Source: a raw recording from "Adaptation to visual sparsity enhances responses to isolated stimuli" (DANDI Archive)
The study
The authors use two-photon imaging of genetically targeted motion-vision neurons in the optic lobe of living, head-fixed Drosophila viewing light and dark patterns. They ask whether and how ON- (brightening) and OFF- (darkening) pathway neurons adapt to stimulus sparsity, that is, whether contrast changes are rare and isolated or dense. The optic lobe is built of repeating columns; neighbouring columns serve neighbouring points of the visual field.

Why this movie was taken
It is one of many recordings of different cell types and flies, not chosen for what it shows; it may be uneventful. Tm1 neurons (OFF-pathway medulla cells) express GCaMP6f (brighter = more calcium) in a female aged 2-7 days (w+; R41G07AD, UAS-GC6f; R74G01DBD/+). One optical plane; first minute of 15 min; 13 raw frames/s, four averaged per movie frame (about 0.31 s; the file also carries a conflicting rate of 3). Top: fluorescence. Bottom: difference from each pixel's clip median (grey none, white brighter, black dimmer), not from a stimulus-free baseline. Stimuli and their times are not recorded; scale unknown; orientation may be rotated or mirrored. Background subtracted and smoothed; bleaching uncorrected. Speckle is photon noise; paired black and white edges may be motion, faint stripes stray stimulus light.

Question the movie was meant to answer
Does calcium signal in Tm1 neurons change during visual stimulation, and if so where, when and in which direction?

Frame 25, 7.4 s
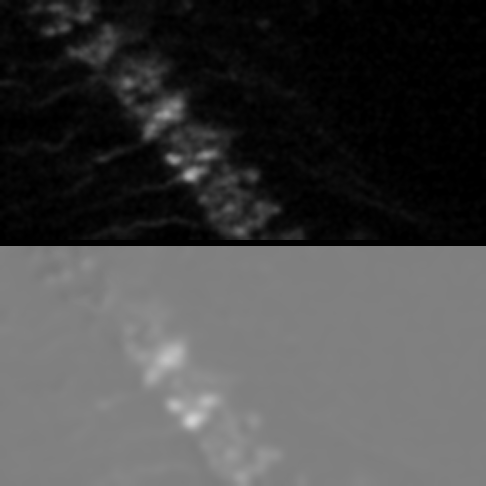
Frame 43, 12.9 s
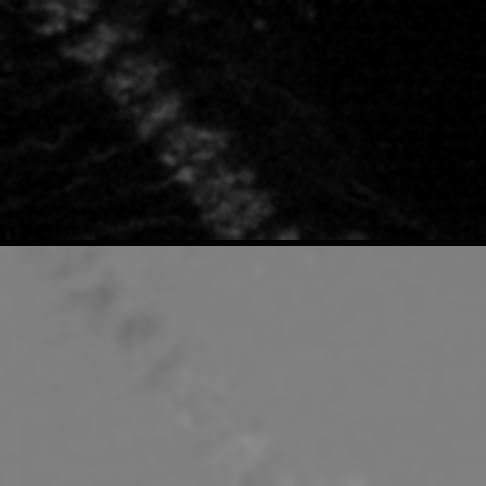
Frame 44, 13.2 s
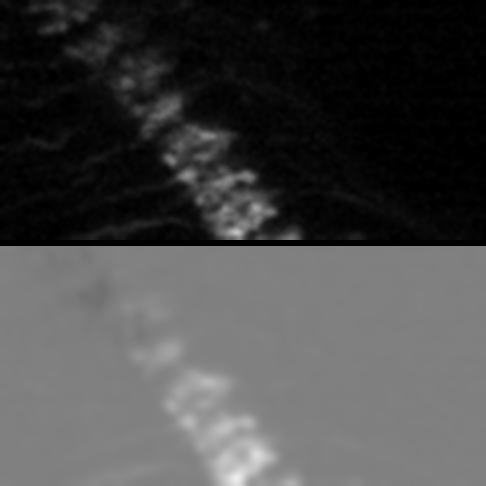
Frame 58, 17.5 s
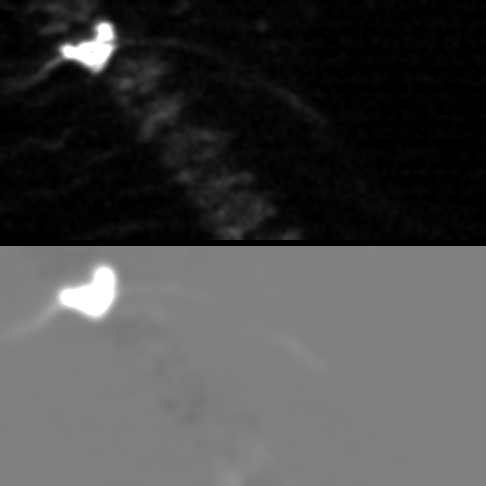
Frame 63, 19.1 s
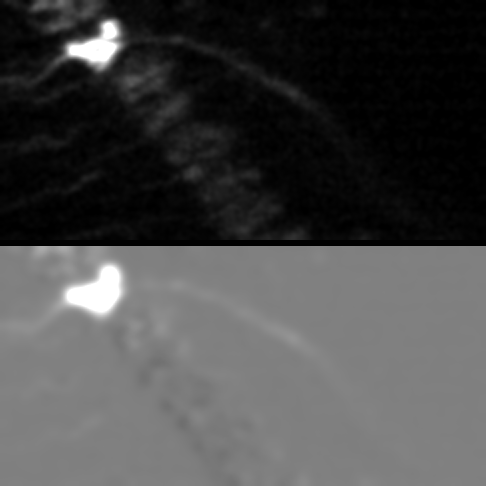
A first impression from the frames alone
Two interleaved arbors are recruited in the opposite order to their position along the row. Seen: in waves travelling toward the end cluster, the knots nearest it lead. At 7.4, 43.7 and 56.0 s they are bright while the rest of their cluster is weaker, and at 44.0 s the cluster evens out as they dim. In waves coming from the end cluster, the rest of the cluster and the band-like arbor are already raised at 13.2 and 49.5 s while the knots lag; the knots are bright by 13.5 and 50.5 s. The knots thus behave as if their visual position lay nearer the outermost end than their anatomy suggests, in both directions. The 19.4 s wave is too even to help. Inference: the plane may cut two rows of the hexagonal column lattice, so neighbouring knots belong to cells with displaced receptive fields, or the edge may move obliquely to the row. A true local disorder of the map is the more surprising option.

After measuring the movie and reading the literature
Overlapping neighbour cells may fire in swapped order
In one fly, a motion-vision cell with three bright knots responded slightly out of turn with the cell it overlaps in 6 of 8 sweeping responses, probably because the thin optical slice catches cells from two neighbouring rows of the eye's map, though the cause was not tested.

Tests that would settle this could not be run: no stimulus record, no z-stack, no receptive-field maps, no full-rate frames. What follows is timing from one pair of cells in one fly.

Tm1 cells come one per column, so a sweeping stimulus should recruit them in map order. The first reader saw three knots in a mid-row cluster break that order.

The knots are their own unit. They fire almost alone around 42.5 s, while the remainder of the cluster fires without them around 22 s. The cluster is thus at least two overlapping arbors, K (knots) and M (remainder), and the band-like arm is a third unit, not part of M.

I compared how each wave's signal divides between two successive frames. K deviates in the reported direction in 6 of 8 waves: it lags M in 4 of 4 waves from the end cluster, and leads in 2 of 4 toward it. At 31.7 s it follows anatomical order; at 7.4 s it is brighter but not earlier. The direction effect is 0.22+/-0.07, exact p 0.029, and drops to 0.14 without the wave near 56 s. All three knots agree after registration. Without registration the effect is weaker (p 0.086) and two of three single knots lose it. Fixed kinetics of K cannot reverse with direction.

Could processing produce it? Four raw frames are averaged, so the inferred 50-130 ms differences lie inside one 308 ms movie frame and are read from amplitude ratios, not seen as onsets. Averaging alone should not reverse sign with direction, but residual motion or focus change could contribute. Smoothing mixes K with M, which should shrink rather than create a difference. The single optical plane is itself my leading explanation: a slice flattens columns at different depths onto one strip. The one-minute excerpt limits the count to eight waves.

K lies only 6 px beyond M along a strip 84 px long between the outermost measured centres, so 'opposite order' describes two nearly co-located cells. E1 and A swap as well, in 8 of 8 waves, a smaller post hoc effect. Five of 7 units have an in-plane neurite; M and E2 have none, suggesting M belongs to another row. Against this, the side-of-strip model reaches only p 0.07-0.17, and neurite-defined rows do not match timing-defined rows.

None of five other movies shows the swap, but none tests it well.

The nearest paper, an EM study of the chiasm, reports hexagonal Tm1 columns with preserved topology; another reports medulla rows that are not straight. Interleaved neighbours in one plane are therefore expected. The source paper was not accessible.

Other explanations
1. No real inversion: timing noise, unmixing error and chance on two cells 6 px apart. About 25%. For: 2 of 4 toward waves fail; one pair chosen because it looked odd; p 0.029 with no correction for that choice; wave 183 is influential. Against: 4 of 4 from waves agree in sign, all three knots agree when registered, split-half scatter is tenfold smaller.
2. Motion, registration or focus artefact: about 7%. For: unregistered effect is weaker and two of three knots lose it; focus shifts cannot be measured in one plane. Against: shifts vary within each direction, and larger unregistered ROIs keep the sign in 6 of 8 waves.
3. True local map disorder: about 4%. For: order reverses with direction. Against: overlapping centres need no map error; EM reports preserved topology.
4. Gain or kinetics of K: about 4%. Explains wave 25's brightness, not reversed timing.
5. Knots being part of M: very unlikely, since each lights alone.

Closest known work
NEAREST: PMC6797552 (opened, passages): EM of the second optic chiasm. Tm1 is one per column, columns form a hexagonal array in medulla and lobula, and topology is preserved. Same: cell type and lattice. Differs: anatomy only. Left as new: a sub-frame timing swap between two overlapping Tm1 arbors in one recording, which the lattice makes unsurprising.
PMC12488493 (opened, passages): eye map of medulla columns; rows of Mi1 cells are not generally straight, hexagons irregular. Differs: no calcium timing.
PMC8371135 (opened, passages): Tm1 terminals with confined receptive fields for dark bars; neighbour order not examined in the passages read.
PMC10882054 (opened, passages): Tm9 input heterogeneity; wiring, not position.
PMC13211874 (opened, passages): moving edges and ROI selection; not neighbour order.

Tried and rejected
Unregistered repeat: weaker, p 0.086 for the ROI and two of three single knots lost; my earlier statement that the effect simply survives without registration was too strong. NMF alone merged M and A; replaced by templates from isolated events. Oblique coordinates along neurites: do not remove the swap. Row offset from neurites: not decisive. Pixelwise residual reproducibility: too weak even in the main movie, so discarded as a test of absence. K versus B: difference only 0.058+/-0.031, so K's place relative to B is unresolved. Scripts that failed were redone.

